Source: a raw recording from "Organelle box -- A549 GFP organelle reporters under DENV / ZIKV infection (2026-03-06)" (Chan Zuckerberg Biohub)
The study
Live human lung adenocarcinoma A549 cells, each well carrying one GFP-tagged organelle marker, were imaged every 6 h on a spinning-disk confocal, either uninfected (two wells) or with Dengue or Zika virus. The collection lets organelle markers and label-free cell structure be compared across these conditions.

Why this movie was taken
It is one field of an uninfected control well (A5) for the ATP1B3 marker; other fields come from A5, a second control well (B5), a Dengue well (C5) and a Zika well (D5). Left panel: GFP-tagged ATP1B3, a plasma membrane marker, as a maximum projection that may not span the whole cell depth, gamma 0.7, fixed contrast; the brightest parts can saturate. Right panel: label-free phase of the same field, one plane, reconstructed from brightfield. 0.353 µm per pixel. Only 4 frames, at 0, 6, 12 and 18 h after the first; filming began a few hours after virus was added to the infected wells. Cells can move, divide or detach unseen between frames. No correction for bleaching, drift or focus was added. Fields of one well may overlap and are not independent replicates. The field was not chosen for any event and may be uneventful.

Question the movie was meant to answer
Without virus, what do the ATP1B3-GFP distribution and brightness, and the cells' shape, number and arrangement, look like over 18 h, as a baseline for the infected wells?

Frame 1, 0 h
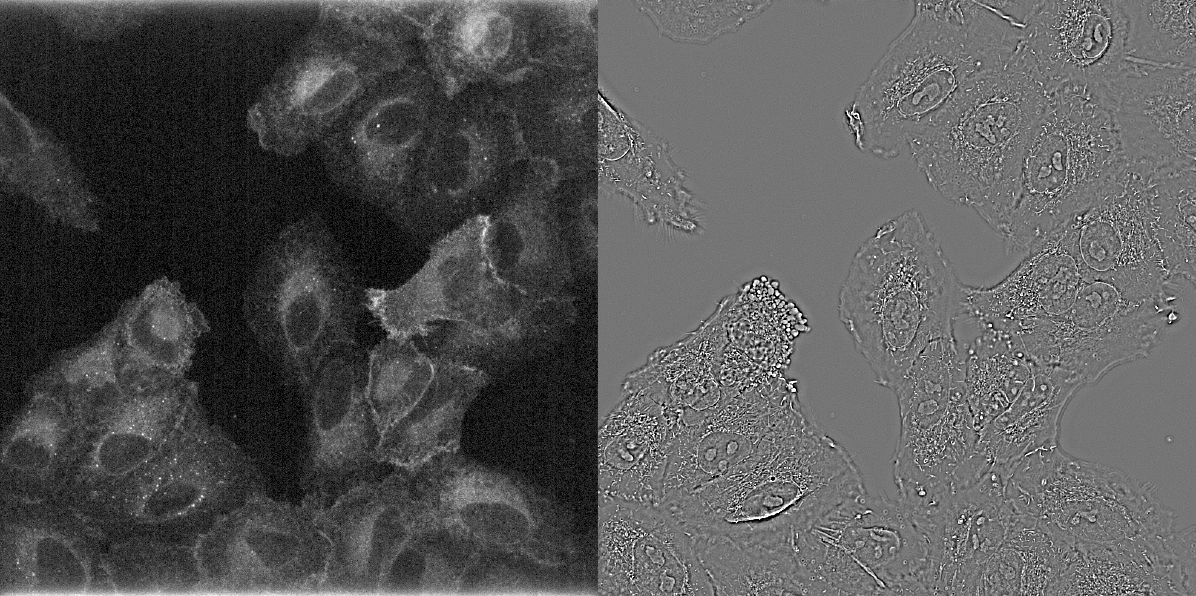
These A549 lung carcinoma cells form a living, subconfluent epithelial culture without virus. Most already touch in one patchy sheet, whose groups are joined around large bare areas covering about a third of the field; a few cells lie apart. ATP1B3 is the β3 subunit of the Na,K-ATPase, the pump that exports three sodium ions and imports two potassium ions per ATP. In other cells, β subunits pair with the catalytic α subunit in the ER, are glycosylated, and escort it through the Golgi to the plasma membrane [PMC8192048].

Both ends of that route are probably visible here. ATP1B3-GFP lines some cell-cell borders and ruffled free edges, most strongly in a few cells of the central group. Many cells also hold a perinuclear haze, a faint rim around a dark nucleus, and scattered puncta; an upper cell at the free edge has a bright patch beside its nucleus. These suggest an ER and Golgi pool, though membrane above and below the nucleus adds to a projection; the puncta may be endosomes or lysosomes. Expression varies from cell to cell.

Most cells are flat, with clear nuclei and nucleoli. The tip of the left group is packed with granules or blebs, where a cell may be stressed or rounding up. The next 18 h will show how much growth, movement and pump redistribution occurs without Dengue or Zika, which remodel the ER.

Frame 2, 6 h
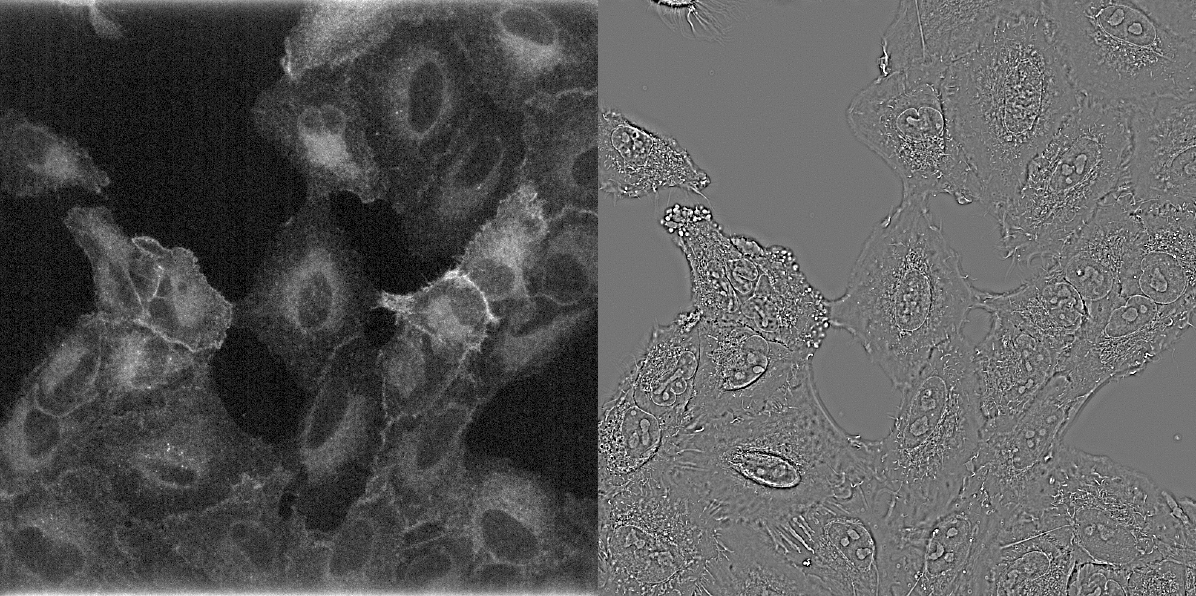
The sheet is bridging its own gaps as cells spread and migrate into bare substrate. The large central cell now sends thin processes to the cells above it and to the left group, cutting the single branching gap into separate, enclosed pieces. Bare area falls from about 33% to 26% of the field, and some borders are smoothly concave, suggesting actomyosin tension between attachment points.

At the left group's tip, several closely packed cells now share sharp ATP1B3-lined borders where one granular cell was prominent. That cell may have divided or neighbours may have moved in; six hours hides which. The cells there are still beaded along their free edges but spread and attached, which weakens my suggestion of stress or rounding up. The sharper lines could reflect pump held at new contacts, or steeper, overlapping membranes seen in projection.

On the right, two similarly bright neighbours stand where one bright cell was prominent. They might be sisters, but no mitosis is visible and one could have moved in. The upper cell's lobed or paired nucleus sits beside a compact ATP1B3 patch, probably a Golgi-rich secretory pool, much like the patch in the cell near this place at 0 h. Perinuclear haze persists elsewhere, so both surface and internal pools belong to the uninfected baseline.

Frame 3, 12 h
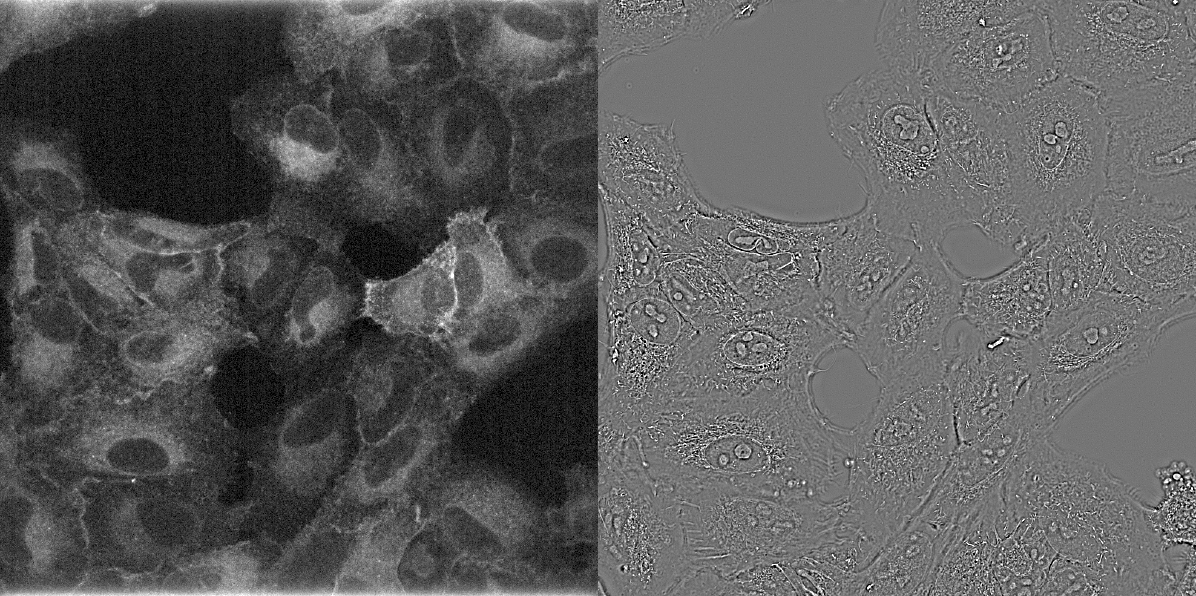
The patchy sheet is becoming nearly continuous as cells spread into the gaps and dock along broad contacts; bare area is down to about 18% of the field. The thin bridges of 6 h have widened into full contacts between the left, central and upper cells. The hole they enclosed has roughly halved in area and rounded up to about 24 µm across. Cells from beyond the field have also spread in beside the large upper gap. That gap has a long, smooth, concave margin with a cell stretched along it, which fits my earlier suggestion of actomyosin tension, although actin is not labelled. The lower-right gap has not closed further.

Two smaller cells, lying side by side, occupy the large central cell's place. They are probably its daughters, but migration could also have placed them there.

The left group's beaded free edge has gone as its cells spread and gained neighbours. ATP1B3 now marks their new borders, while the brightest pair on the right keeps strong shared and ruffled edges, so surface pump persists as contacts rearrange. Juxtanuclear patches remain, probably secretory pools. At the lower right margin, a compact granular cell, dim for ATP1B3, has appeared; it may be rounding for division, stressed or newly arrived.

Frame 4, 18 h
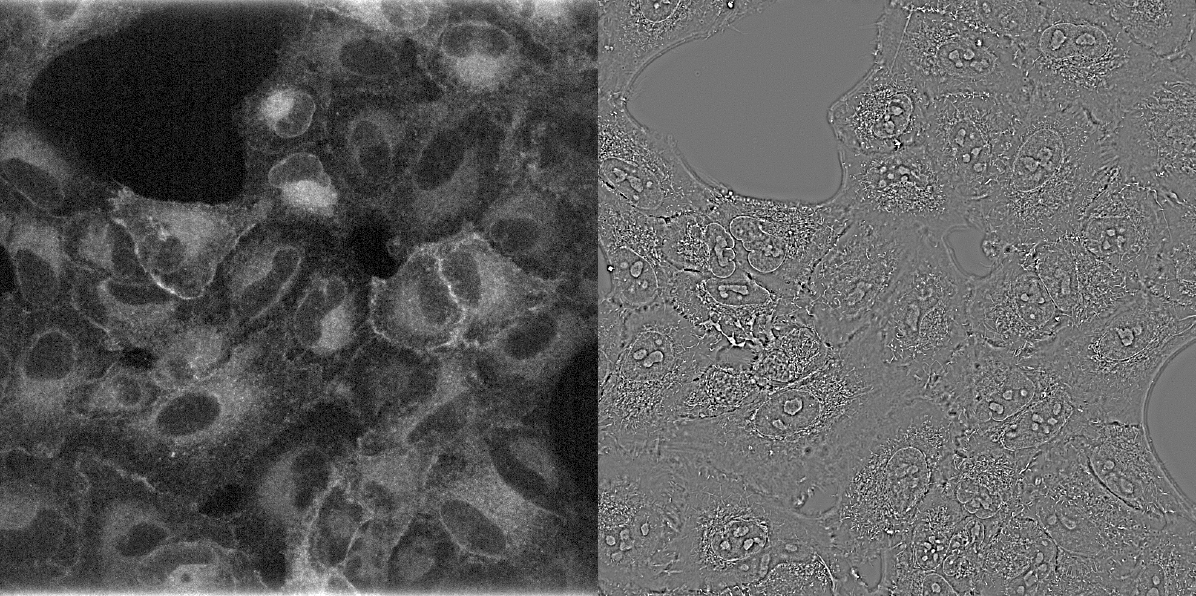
The culture is still closing into a sheet and is more crowded, with about 11% of the field bare. The round central hole has filled in, so its edge advanced at least 12 µm; the small one beside the bright pair has halved, and the lower-right gap has receded behind a smooth concave margin. The large upper gap closes more slowly, by roughly 4 µm of edge.

The upper cell with the compact ATP1B3 patch has been replaced by two smaller cells, each with a similarly bright patch beside its nucleus. They are probably its daughters, though mitosis fell between frames. In the left group, two compact cells with small nuclei lacking clear nucleoli stand where a flat cell with a large nucleus lay, beside a small new gap. They look recently divided and still respreading, though retraction from stress is possible.

In one presumed daughter of the central cell, the patch sits in the bent nucleus's indentation, as a Golgi would. The bright pair keeps its shared border, and the left cell's ruffled edge is now mostly a continuous outline. A cell on the upper gap's margin has broadened, and part of its border with dimmer neighbours is as bright as the pair's. The compact granular cell at the lower right has gone; it may have spread, divided or detached.

Without virus, this field's baseline is therefore growth, gap closure, and coexisting surface and perinuclear pools.

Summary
These A549 cells maintain their ion gradients with Na,K-ATPase, whose β3 subunit carries the GFP. In other cells, β subunits pair with α in the ER and pass through the Golgi to the plasma membrane [PMC8192048]. Signal at borders and ruffled free edges, together with perinuclear haze, nuclear rims and juxtanuclear patches, probably shows both ends of that route here.

At 0 h most cells already touched in a patchy sheet around large gaps. By 6 h they had sent processes across the gaps and enclosed some of them, and by 12 h broad contacts had made the sheet nearly continuous, with smooth, concave margins and shrinking holes. By 18 h the round central hole had filled, another had shrunk and the sheet was more crowded, though the large upper gap remained. Bare area fell from about 33% to 26%, 18% and 11% of the field.

In several places one cell was followed by two: the bright pair by 6 h, the central cell by 12 h, and the upper cell and a left-group cell by 18 h. Division is likely for some, most clearly the last two, but no mitosis was captured and cells could also have moved in. Neighbours rearranged while surface and internal ATP1B3 persisted, and expression stayed uneven between cells.

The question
The movie answers it partly. All four frames show the uninfected pattern: diffuse perinuclear signal, variable border labelling and a few bright cells. Median signal over cell-covered area rose by roughly a fifth to a quarter over 18 h, with no net loss that would suggest strong bleaching. Two control fields from the second well changed from slightly down to about 16% up, so this rise is modest; crowding, which thickens cells, could produce it without more pump per cell.

Cells stayed mostly flat, with clear nuclei and nucleoli, while coverage rose from about two thirds to nine tenths of the field and nuclei, counted roughly by eye, from the high twenties to about forty, through spreading, migration and probable division. Gaps also closed in the three other uninfected fields examined. Granular or compact cells appeared at 0, 12 and 18 h without virus, so one such cell in an infected well would not prove a viral effect. Infected wells should be compared at matched time and density. A few fields from two wells only hint at normal variation.

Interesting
1. The bright pair kept a strong shared border at 6, 12 and 18 h, as two tagged membranes adding together would predict. Yet a bright cell's border with a dimmer neighbour was comparably strong at 0 h, and at 18 h part of the upper-margin cell's border matched or exceeded the pair's. Doubling alone therefore does not explain the brightest borders; steep or folded membrane, or local retention of the pump, may contribute. In other epithelia β1 subunits adhere across contacts [PMC6539428]; whether β3 does so here is unknown. Photobleaching recovery, and optical sections of mixed tagged and untagged cells, could separate these.

2. The compact ATP1B3 patch in the upper cell at 6 and 12 h, probably present at 0 h too, was matched by similar patches in its two apparent daughters at 18 h. Inherited expression and a reassembled Golgi are likely, though lineage is unproven. Imaging every few minutes with a Golgi marker would test this; glycosidase sensitivity (Endo H) would show how much β3 remains immature.

3. Concave margins and the rounded, closing hole suggest actomyosin tension, perhaps a purse string, which other epithelia favour at concave edges [PMC12527913]. The 24 µm hole closed completely between 12 and 18 h while the large upper gap's edge moved only about 4 µm, so closure was not uniform. Confidence is moderate, since spreading from the edge could also fill holes. Live actin imaging, laser cutting of the margin and myosin inhibition would distinguish these.

